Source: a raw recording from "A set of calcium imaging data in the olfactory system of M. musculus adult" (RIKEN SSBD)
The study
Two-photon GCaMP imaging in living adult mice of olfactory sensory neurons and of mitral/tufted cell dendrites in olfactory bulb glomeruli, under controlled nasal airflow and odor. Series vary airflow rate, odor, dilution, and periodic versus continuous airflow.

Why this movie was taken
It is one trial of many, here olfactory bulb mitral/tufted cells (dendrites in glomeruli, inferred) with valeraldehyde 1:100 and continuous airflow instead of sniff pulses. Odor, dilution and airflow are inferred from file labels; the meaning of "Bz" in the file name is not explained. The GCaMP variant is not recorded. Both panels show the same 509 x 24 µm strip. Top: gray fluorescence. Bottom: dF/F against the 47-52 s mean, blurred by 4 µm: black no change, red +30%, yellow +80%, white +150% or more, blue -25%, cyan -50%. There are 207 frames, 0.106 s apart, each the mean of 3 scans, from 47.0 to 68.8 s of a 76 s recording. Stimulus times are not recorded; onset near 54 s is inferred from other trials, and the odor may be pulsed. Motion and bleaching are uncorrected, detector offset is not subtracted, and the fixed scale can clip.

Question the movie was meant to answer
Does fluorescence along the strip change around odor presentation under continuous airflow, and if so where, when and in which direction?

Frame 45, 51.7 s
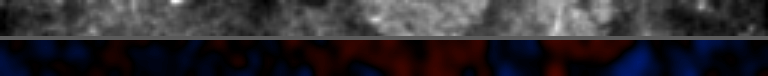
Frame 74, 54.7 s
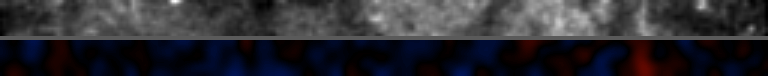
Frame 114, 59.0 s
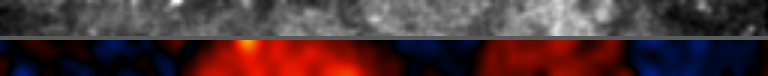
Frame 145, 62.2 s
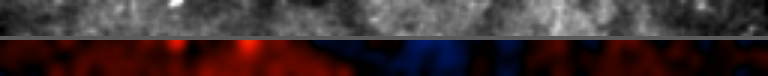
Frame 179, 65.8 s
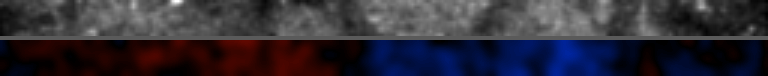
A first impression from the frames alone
Near-metronomic calcium train with a period of about 0.6 s under nominally continuous airflow. The kymograph shows ten peaks at nearly equal spacing (about 5-6 frames), starting and stopping abruptly with no such rhythm before or after. Each rises within about one frame across both lobes together. Such regularity and sudden ending suggest an external clock (odor pulses, or breathing that gates odor arrival) more than free-running external tufted-cell bursting, which would probably jitter or slow. If airflow and odor really were continuous, a circuit or breathing rhythm revealed only by odor would be notable. The rhythm is seen; its source is unknown.

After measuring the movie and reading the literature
Odor-evoked 0.6 s beat in olfactory glomeruli
In one recording, a two-lobed patch of mouse olfactory bulb flashed ten times at a steady 0.6-second beat during the presumed odor period and not before or after, but the recording cannot show whether the beat came from outside (pulsed odor, airflow, breathing) or from the bulb itself.

The test that would decide the cause could not be run: there is no valve, airflow or breathing trace, and no periodic-airflow or repeat trial. What follows concerns one domain in one trial.

A two-lobed domain of presumed mitral/tufted dendrites, without detectable rhythm before the odor, fires ten large calcium transients between 54.99 and 60.48 s, 10 of 10 in both lobes, then stops. The observation is correct. Intervals are 0.58-0.64 s, and from the second event the period is 0.603 +/- 0.002 s. Pre- and post-odor segments give at most 0.025 modulation at this period against about 0.9 during. Saturation, frame repeats and tissue shift do not explain it; averaging three scans would pass a faster rhythm folding to this rate at 2% or less.

The first reader inferred an external clock from the regularity. This is weaker than it looks. Events 2-10 are as tight as a clock, but all ten together are not: a jitter-free clock never gave their scatter in 1500 simulations, whereas 10-30 ms of jitter per cycle did readily. A shorter latency of the first, largest event could rescue the clock. The simulation also overstates measurement error for events 2-10, so these limits are approximate. A loosely timed burster is disfavoured; a well synchronized one is not.

The neighbours also fail to settle it. The left glomerulus bursts in 1 of 10 cycles, about 0.2 s after the lobes; the right holds a plateau near +0.25 with a small, later-phase ripple. Ten odor pulses might be expected to drive them repeatedly, but adaptation or feed-forward inhibition could prevent it. Dips after each lobe burst occur in 8 of 9 cycles in three regions, where null windows reach 7, so lateral inhibition is only suggested. After the last burst the lobes undershoot to about -0.42 and rebound, showing suppression of unknown origin.

Prior work tilts modestly toward outside pacing. In rats, continuous deodorized nasal airflow gave no slow rhythm, and later papers cite loss of patterning under continuous flow or odor. Yet external tufted cells are known to burst and to be entrained by input (primary papers unavailable).

I put external pacing at about 48% and a circuit rhythm at about 42%. Neither is shown. The probable source, Iwata et al. 2017, was identified by citation but not read; by name the file belongs to its Figure 8/S8, whose Methods may answer this at once.

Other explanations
1. Circuit rhythm: steady odor input turned into repetitive bursts (external tufted bursting, recurrent excitation then inhibition). About 42%. For: one dominant domain; 1 of 10 cycles in the left neighbour; troughs slightly below baseline and deep final undershoot; ten-event jitter is compatible with 10-30 ms per cycle. Against: high regularity, no slowing over events 2-10; no blockade or steady-odor control exists here.
2. Periodic airflow throughout, mislabelled. About 5%. Against: no pre-odor rhythm, though these glomeruli may be airflow-insensitive.
3. Tissue motion from breathing or pulse. About 2%. Against: +200% amplitude, glomerulus-shaped borders, almost no locked shift on the right.
4. Scan, averaging, display or frame-repeat artefact. Below 2%; visible in the gray panel. Averaging three scans cannot create it: rhythms that would fold to 1.66 Hz (7.8, 11.1, 17.2 Hz) are passed at 2.1, 1.0 and 0.4% with a 0.2 s indicator decay, against 41% for a true 1.66 Hz rhythm.
Ripples elsewhere may be lateral inhibition, shared input or out-of-focus light; not separated.

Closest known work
Nearest opened: PMC3027679 (passages): double-tracheotomized rats; periodic nasal flow imposes a slow bulb rhythm, continuous deodorized flow gave none in 27 trials. Same: controlled nasal flow. Differs: rat electrophysiology, no odor in that test. What would be left as new is a strong single-domain rhythm under continuous flow with odor, if the odor is truly steady.
PMC3432043 (passages): mitral/tufted slow membrane oscillations combine afferent and intrinsic parts; cites Sobel and Tank 1993 for no slow patterning with continuous odor. Freely breathing rats, single cells.
PMC6597857 (passages): two-photon imaging in mice with imposed inhalation, excitation and suppression linked to it; inhalation is the clock.
PMC3610170 (passages): glomerular fluorescence follows breathing in anesthetized mice, 0.79 Hz there, 1.66 Hz here.
PMC13116878 (opened): airflow activates many glomeruli; bursting external tufted cells are entrained by input.
PMC8664379 (passages): external tufted bursts in slices; lists Hayar 2004 (PMC6793566) and PMC6729710, both tried and unavailable. Schoppa and Westbrook 2001, title only, not opened.

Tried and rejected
- "Jitter indistinguishable from a perfect clock": true only if the first event is left out; rejected for all ten.
- Excluding 30 ms jitter per cycle: suggested by events 2-10, not upheld with all ten (14% of runs as low).
- Lag-1 interval correlation (-0.23, eight intervals): uninformative.
- Longer interval after smaller burst (r = -0.78, eight points): unused, since frame phase biases both measures.
- Lobe A peak at frame 151: slow rebound, not a beat.
- Firm claim of lateral inhibition at the beat: cycle counts only just exceed, or do not exceed, null windows.
- Bright stripe on the right: ripple within its pre/post range; no claim.
- Motion, saturation, repeats, aliasing: not supported.
- Comparison with periodic-airflow trials: impossible, no other movies.

